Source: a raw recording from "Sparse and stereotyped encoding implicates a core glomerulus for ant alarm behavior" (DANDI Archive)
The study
The authors use two-photon calcium imaging of the antennal lobe, the brain's first smell centre, in living clonal raider ants (Ooceraea biroi). They give alarm pheromones, general odorants or paraffin oil (negative control) and ask how alarm pheromones are represented across glomeruli and how alike this is between individuals.

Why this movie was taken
It is one of many recordings in the unilateral alarm pheromone set, not chosen for what it shows; it may be uneventful. A transgenic worker, 98-104 days into adulthood, expresses GCaMP6s (brighter when calcium rises) in olfactory sensory neurons, whose axons end in the glomeruli. The alarm pheromone 4-methyl-3-heptanone (12%) is given from 2.3 to 7.3 s. Right antennal lobe; up is lateral, right is anterior, though the picture may be rotated or mirrored. Left: fluorescence, fixed contrast, dim planes brightened. Right: largest dF/F among planes against the first two volumes, black 0% or less, white +150%; falls are not shown. Maximum projection of 8 planes, 15 µm apart, at 35-140 µm depth, so depth is lost. 40 volumes, about 1.2 s apart, 0 to 47.18 s; 0.385 µm per pixel. Sideways movement was cancelled per plane; bleaching and depth drift were not corrected, and movement can cause speckle, patches or bright edges at right.

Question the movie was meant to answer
Does fluorescence in the antennal lobe change around the odour pulse, and if so where, when and for how long?

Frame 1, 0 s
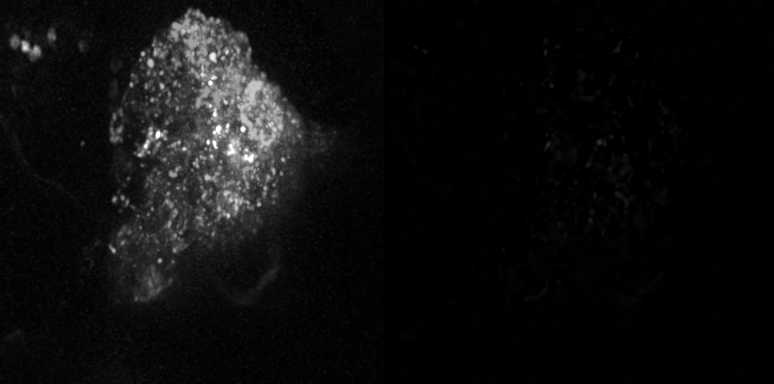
The antennal lobe of this worker is at rest, holding the axon endings of olfactory sensory neurons whose cell bodies sit in the antenna. In ants, neurons sharing an odorant receptor generally converge on one glomerulus, where they excite projection neurons and local interneurons; clonal raider ants have roughly 500 glomeruli. An odour that opens these receptors depolarises the neurons, spikes travel down the antennal nerve, and calcium enters the terminals. GCaMP6s then brightens there, so the signal reports sensory input rather than the lobe's output.

The resting sensor fills the lobe as a crowded mosaic of grainy patches and small bright spots, probably glomeruli and dense axon endings overlaid from several depths. The lobe tapers at its anterior side into a faint tract, possibly the entering antennal nerve. The few round bright bodies lying apart from it cannot be identified here.

The 4-methyl-3-heptanone pulse starts at 2.3 s and will test which glomeruli this alarm pheromone recruits. No glomerulus is yet active above baseline: dF/F is nearly black, with only faint scattered flecks that suit noise or slight motion. This volume helps define the baseline, so its near-zero change is partly built in and high ongoing activity would not show.

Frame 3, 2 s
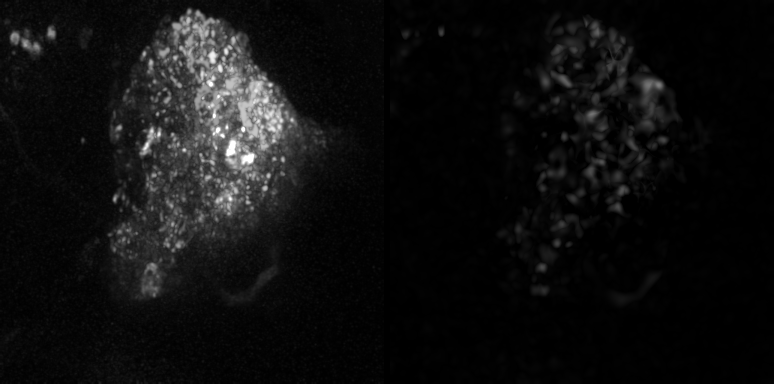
The antennal lobe has probably shifted in depth just as the pulse begins, so this volume, near 2.4 s, cannot yet be read as a clear odour response. Weak dF/F rises appear across most of the lobe at once, as crescents and slivers between patches rather than whole filled glomeruli. The resting mosaic changes its pattern with them, and the curved strand outside the lobe and one of the detached bodies also gain signal. Shared change in structures so far apart fits tissue moving through the imaging planes; muscle contraction, or a reaction to the odour or its airflow, could cause that.

The broader rise near the lobe's anterior-lateral edge is the best candidate for early calcium entry into sensory terminals. But the mosaic there is rearranged too, so it needs to persist and strengthen. The very bright central spots grew by 1 s, before the odour, so the pheromone did not cause that.

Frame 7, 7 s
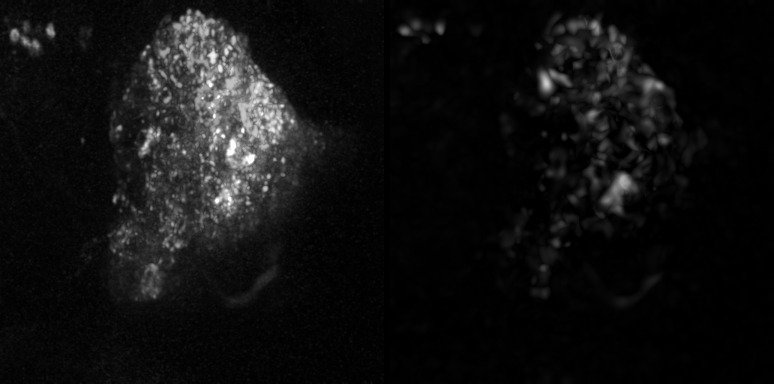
Calcium has probably begun entering a small set of sensory terminals, giving the first convincing candidate for an odour response as the 4-methyl-3-heptanone pulse ends. A compact patch just medial to the very bright central spots rises abruptly between 6 and 7 s. It fills as a block rather than as slivers, and the GCaMP6s mosaic brightens at the same place, which fits one glomerulus or a few overlapping ones. A smaller spot on the lobe's posterior-lateral edge builds more gradually, from about 5 s. The roughly 4 to 5 s lag after nominal onset probably includes odour travel to the antenna, because sensory transduction and GCaMP6s are generally faster.

Most other glomeruli keep the weak pattern present since 2 s, so that looks like a lasting displacement; the anterior-lateral candidate has not strengthened and is now less convincing. The detached bodies also gain signal, so further movement remains possible, and the medial patch must persist beyond this volume.

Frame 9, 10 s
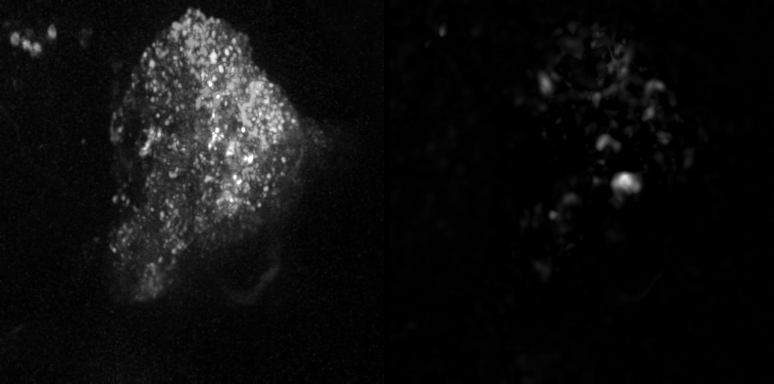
One compact glomerulus, or a few overlapping ones, is probably still receiving alarm pheromone input about 2.4 s after the pulse ended. The lateral part of the medial patch stays in place through 8 s, then becomes rounder and reaches its strongest dF/F so far. Meanwhile the weak signal across the rest of the lobe, the curved strand and the detached bodies largely fades. This suggests that the tissue has moved back toward its baseline depth, so the shift was not lasting as I suggested earlier. A rise that outlives that shared change is better evidence for calcium in sensory terminals, though residual displacement could still contribute.

The patch's medial extension was already mostly lost by 8 s, so part of the abrupt rise at 7 s was probably movement. A small arc just lateral to the patch now stands out, but needs to persist. The posterior-lateral spot remains, weaker than before. Lingering odour, continued firing and slow GCaMP6s decay could all keep the signal up after the pulse.

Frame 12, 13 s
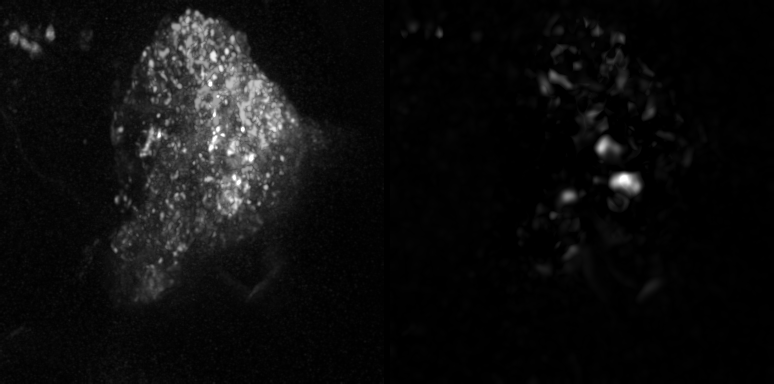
Alarm pheromone input probably now involves at least two glomerular regions, and perhaps three or four, about 6 s after the pulse ended. The medial patch intensifies by 11 s and stays strong through 13 s, so its sensory terminals still hold raised calcium with no clear decay yet. The arc just lateral to it has persisted and filled into a compact patch, strongest at 13 s, which makes it a better candidate for a second active glomerulus. A third, weaker patch posterior-medial to the main one also becomes more compact. Both newer patches dip at 12 s, so their growth is not smooth, and movement may be altering their apparent strength.

The posterior-lateral spot jumps at 12 s as the detached bodies brighten, then weakens again, so movement clearly adds to it. It does not fall back to rest, however: at 11 and 13 s it stays roughly 30% above baseline, more than at 4 s, although the mosaic around it now looks more like its resting state. Some raised calcium in its terminals therefore remains possible. The curved strand changes shape, and a ring borders the medial patch at 13 s, so the tissue is probably still shifting. Prolonged odour exposure, sustained firing or slow calcium clearance could each maintain these signals.

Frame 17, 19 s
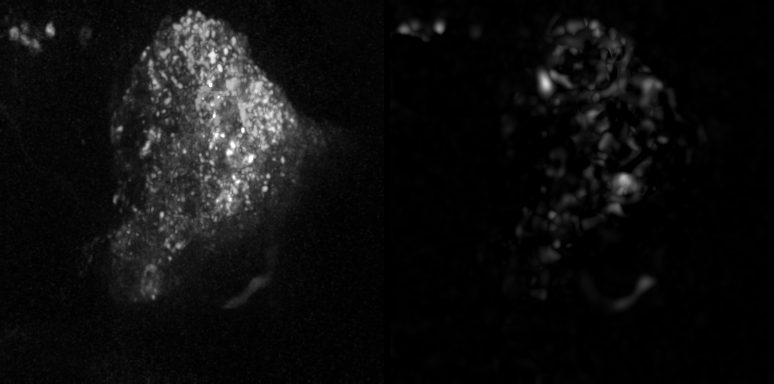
The alarm pheromone signal is probably ending, with different glomerular regions losing it at different times. The two weaker candidates go first: the patch lateral to the main one drops sharply by 15 s and then lingers faintly, while the posterior-medial one fades more gradually into the surrounding flecks. The main medial patch holds strong dF/F through 18 s, almost 11 s after the pulse, then falls abruptly by 19 s, leaving a smaller, dimmer core. Its terminals may have kept calcium high because their receptors are more sensitive to residual 4-methyl-3-heptanone, or because they clear calcium more slowly.

The sudden fall at 19 s is not clean evidence of calcium clearance. In that volume, slivers and arcs spread across the lobe, and the posterior-lateral spot, detached bodies and curved strand also gain signal, so the tissue has probably shifted in depth again, perhaps moving the glomerulus partly out of its plane. Later volumes must show whether the patch returns.

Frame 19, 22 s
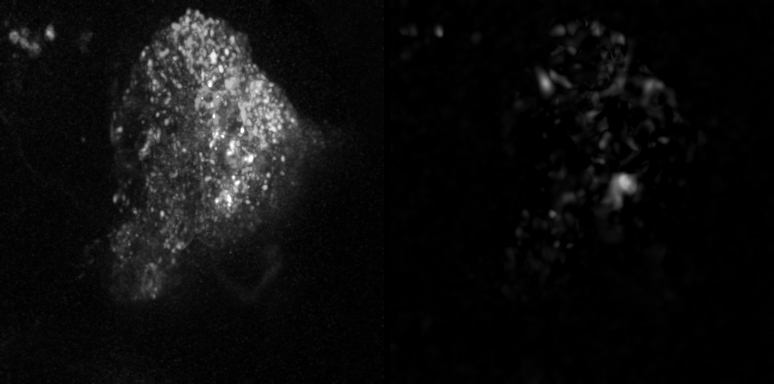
The main medial glomerulus has probably kept raised calcium in its sensory terminals about 15 s after the pulse, so I was premature at 19 s in saying its signal was ending. Its patch weakens further at 21 s, just as slivers across the lobe, the posterior-lateral spot and the curved strand gain signal. By 22 s those shared changes recede, and the patch regains a strong, filled core. A glomerulus moving out of its plane and back explains this better than calcium being cleared and then re-entering within one volume.

If the tissue is back near its baseline depth, the remaining dF/F should be mostly calcium. The strand now forms a fainter, open loop, however, so its depth may instead be new. The patch's posterior-medial extension appears abruptly with this shift, as a similar one did at 7 s, and is less secure than the core. The lateral candidate does not clearly return. Lingering odour or prolonged firing could sustain the core.

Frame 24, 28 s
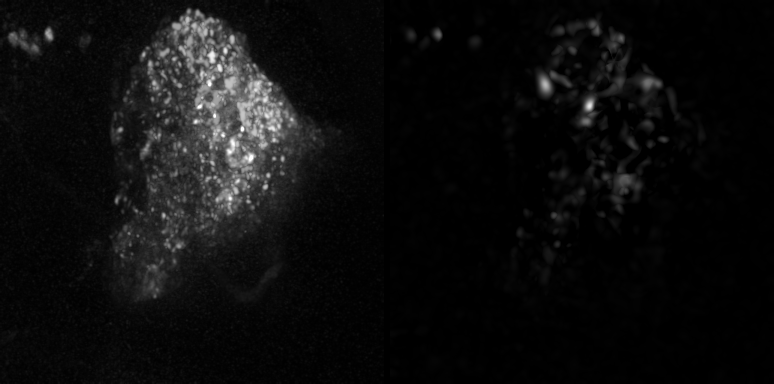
The main medial glomerulus is probably now losing its raised calcium, about 20 s after the alarm pheromone pulse. The curved strand's dF/F rises at 23, 25 and 27 s but nearly vanishes at 22, 24 and 28 s, so the tissue is probably moving back and forth. Across the volumes in which the strand vanishes, the medial core falls step by step, from about 75% to 55% to 34%, and it is also weakest at 27 s among the others. That is better evidence for falling calcium in its terminals than the drop at 19 s, though slow depth drift could add to it. Waning firing as residual odour clears would explain it.

A small pair of spots anterior-medial to the posterior-lateral spot emerges at 24 s and strengthens through 28 s to about 66%, whether the strand is gaining or losing signal. The mosaic around the pair hardly changes meanwhile, so calcium in a few terminals now explains it better than drift. Starting about 17 s after the pulse, it is more likely spontaneous activity than a direct odour response. The posterior-lateral spot still varies partly with the detached bodies, as movement would predict.

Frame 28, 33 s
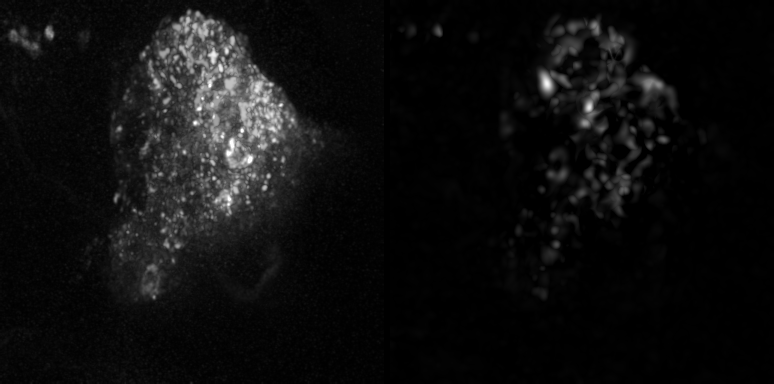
The alarm pheromone input to the main medial glomerulus has probably largely faded about 25 s after the pulse. Its patch stays weak from 28 through 31 s whether the curved strand gains dF/F, at 29 and 31 s, or loses it, at 28 and 30 s. Movement back and forth therefore does not bring the strong core back as it did at 22 s, which supports falling calcium in these terminals, probably as residual odour clears. Slow depth drift remains an alternative.

By 33 s the patch has broken into flecks, while slivers appear across much of the lobe and the anterior-lateral edge brightens. The resting mosaic changes with them, including the very bright central spots, so this is more likely another displacement than new glomerular recruitment.

The pair of spots noted at 28 s weakens by 30 s, then returns to its earlier strength at 33 s, about 70% above baseline. It has therefore lasted some 8 s, as spontaneous calcium entry into a few terminals could, but its recovery coincides with the displacement and so is not secure evidence of renewed firing. The posterior-lateral spot strengthens at 33 s without matching gains in the detached bodies, so they do not always vary together, though the lobe's own shift could still explain it.

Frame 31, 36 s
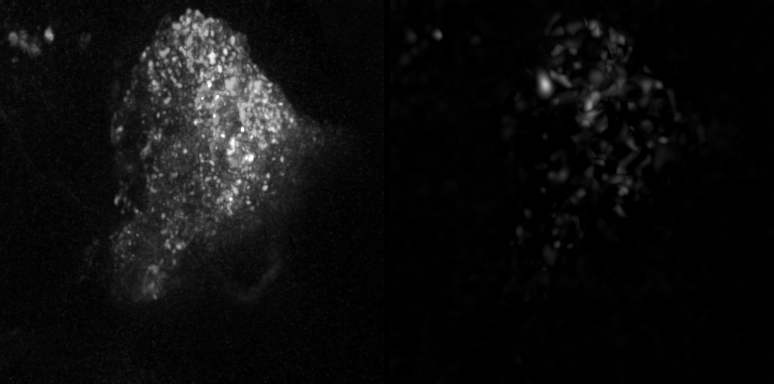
The antennal lobe shows no renewed alarm pheromone response almost 29 s after the pulse. Slivers across the lobe and the brighter anterior-lateral edge persist from 33 through 35 s, then dim together by 36 s. Such a shared fall fits tissue moving partly back from its displaced depth, rather than many glomeruli clearing calcium at once. The main medial glomerulus shows only a compact fleck at 34 s, which shrinks and fades by 36 s, and its strong core does not return as the displacement eases. That supports a sensory input that has largely ended, although slow depth drift could still hide some of it.

The curved strand gains dF/F only at 34 s, while the lobe's pattern barely changes from 33 to 35 s. The strand is therefore a weaker guide to lobe depth than I assumed at 28 and 33 s. The posterior-lateral spot peaks at 34 s, at about 115%, and the nearby pair is also strongest then. Both dim by 36 s, so displacement adds to them, but they keep about 70% and 44% while the anterior-lateral edge drops to 20%. Rapid movement alone does not explain what remains; slow depth drift or calcium in a few terminals could.

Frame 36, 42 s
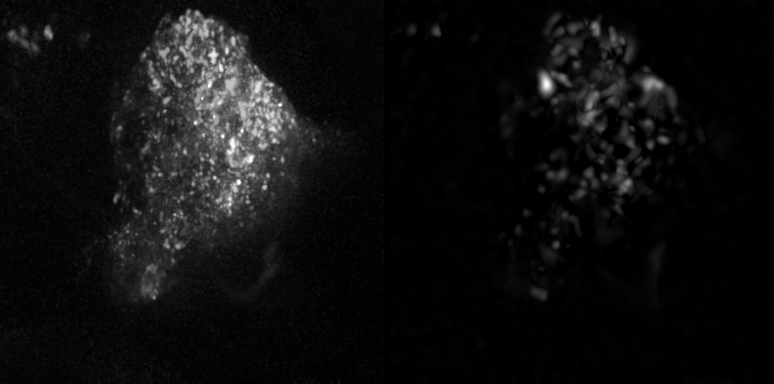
The antennal lobe is most likely still moving through the imaging planes, with no convincing new alarm pheromone input about 34 s after the pulse ended. At 39 s the curved strand and a haze medial to the lobe gain dF/F, largely fade by 40 s, then partly return at 41 and 42 s. Such reversals in structures outside the lobe fit muscle contraction or brain pulsation better than glomerular signalling.

A small patch near the main medial glomerulus strengthens at 41 s, then becomes flecks among many others at 42 s. Brief spontaneous calcium entry is possible, but its timing with the shared changes makes displacement likelier than a renewed odour response.

The anterior-lateral edge stays raised from 38 s and strengthens at 42 s, as slivers spread across the lobe. The posterior-lateral spot persists through both phases of the movement and also brightens at 42 s, so rapid back-and-forth shifts alone do not explain it; slow depth drift or ongoing activity may contribute.

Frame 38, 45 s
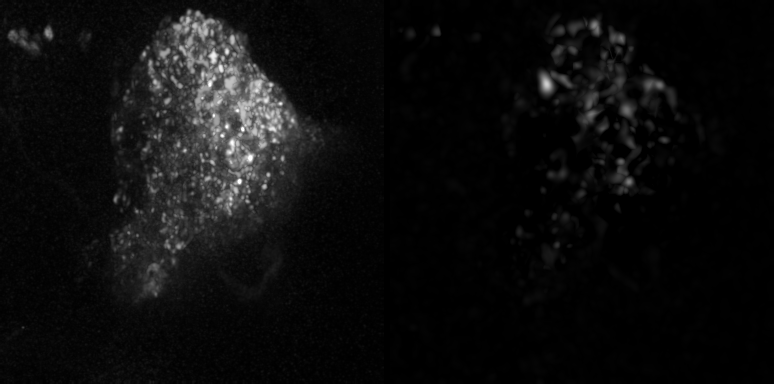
The antennal lobe holds its displaced position through 44 s, then probably moves partly back by 45 s, about 38 s after the pulse, with no clear renewed alarm pheromone response. Slivers across the lobe, the anterior-lateral edge, the detached bodies and the curved strand all lose dF/F together in that last step. The very bright central spots change shape at the same moment, so a depth shift explains this better than many glomeruli clearing calcium at once.

A small spot near the main medial glomerulus remains through 45 s as its surroundings dim. This could be a little remaining calcium or spontaneous firing in a few terminals, but it is far smaller than the core at 13 to 18 s. A rounded patch posterior-medial to the anterior-lateral edge appears only at 45 s, with the shift, so it is not yet evidence of recruitment.

The posterior-lateral spot dims only slightly, so slow drift or ongoing activity still fits it better than rapid movement alone.

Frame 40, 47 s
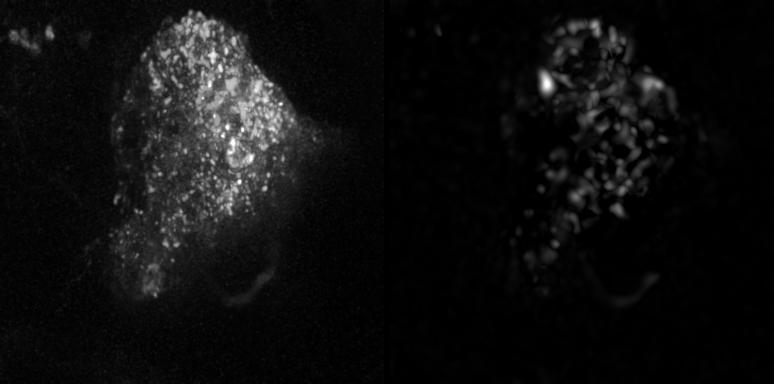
The antennal lobe is probably shifting through the imaging planes again as the recording ends, with no clear alarm pheromone input about 40 s after the pulse. From 45 to 47 s, slivers spread into its medial part, the curved strand regains dF/F, and the very bright central spots rearrange into a ring. The main medial glomerulus does not regain its filled core: the small spot there breaks into flecks. The rounded patch first seen at 45 s weakens only slightly but merges with the spreading slivers, so it gives no support for new recruitment.

The posterior-lateral spot and anterior-lateral edge strengthen while the detached bodies dim. Ongoing activity in their terminals is possible, but such late growth during a shift fits displacement better than a direct odour response.

Across the recording, the main medial glomerulus remains the best response candidate, raised from about 7 s and faint by 28 s. The evidence for its neighbours is weaker. The posterior-lateral spot may combine an early response, since it rose from about 5 s, with later displacement.

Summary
Olfactory sensory neurons in the antenna send axons to glomeruli in the antennal lobe. When an odour opens their receptors, spikes let calcium into the terminals and GCaMP6s brightens, so the movie reports input to the lobe. The lobe started with little change, by construction of the baseline. Near 2.4 s, weak slivers spread across it and structures outside it, which fits tissue moving in depth.

One compact medial region, probably one glomerulus or a few overlapping ones, rose most sharply between 6 and 7 s, near the end of the 4-methyl-3-heptanone pulse. It was strong from 10 to 18 s, dipped at 19 to 21 s as the tissue shifted, was strong again at 22 s, and was faint by 28 s. Its terminals probably held raised calcium for about 20 s, perhaps through lingering odour or continued firing. Two weaker neighbours rose by 13 s and faded from about 15 s. A posterior-lateral spot rose from about 5 s and kept brightening on and off to the end, probably mixing a response with displacement. A pair of spots near it emerged at 24 s, too late for a simple odour response. After 33 s, changes across the lobe mostly fit displacement.

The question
Partly answered. Fluorescence probably changes locally, most clearly in one region just medial to the very bright central spots and possibly in a posterior-lateral spot, while no lobe-wide response is convincing. The medial rise is clear between 6 and 7 s, about 4 to 5 s after nominal onset, and outlasts the pulse by roughly 15 to 20 s. The 10, 13, 18 and 22 s volumes show the filled patch best; at 28 s it is faint, and at 36 and 47 s its core is absent. A repeat of the same odour in the same ant brightens closely matching medial and posterior-lateral places with a similar lag, which makes both more credible. Two neighbours are possible responders from about 10 to 15 s. So few regions fits earlier work, in which 4-methyl-3-heptanone activated a median of 2 to 4 of about 500 glomeruli [PMC11265976]. Repeated depth shifts, slow drift and a roughly 10% fall in lobe fluorescence leave the exact onset, duration and number of glomeruli uncertain, and no paraffin oil trial was available for comparison.

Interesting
1. The main medial region stayed raised long after the pulse. Its neurons could keep firing, or odour could linger at the antenna. I am fairly sure that the signal persisted, since the repeat trial does the same, but unsure why. Measuring odour at the antenna while recording sensory neuron spikes, with repeated pulses of different lengths, would separate these.

2. The lateral and posterior-medial neighbours peaked slightly later and faded sooner than the main region. This could reflect receptors with lower sensitivity to the pheromone. My confidence is low, because both dipped together at 12 s and movement was present. A concentration series with motion-corrected volumes, beside paraffin oil, would test it.

3. The posterior-lateral spot rose from about 5 s, stayed above rest when the tissue was nearest its starting depth, and was strong again at 47 s, when the medial core was gone. The early part could be odour input: the repeat trial lit a spot within about 4 µm strongly from 6 s. The late part is probably drift: with 4-methyl-3-hexanol in the same ant, this place brightened only after about 27 s. My confidence in this split is moderate. A calcium-insensitive fluorophore in the same neurons, with and without odour, would test it.

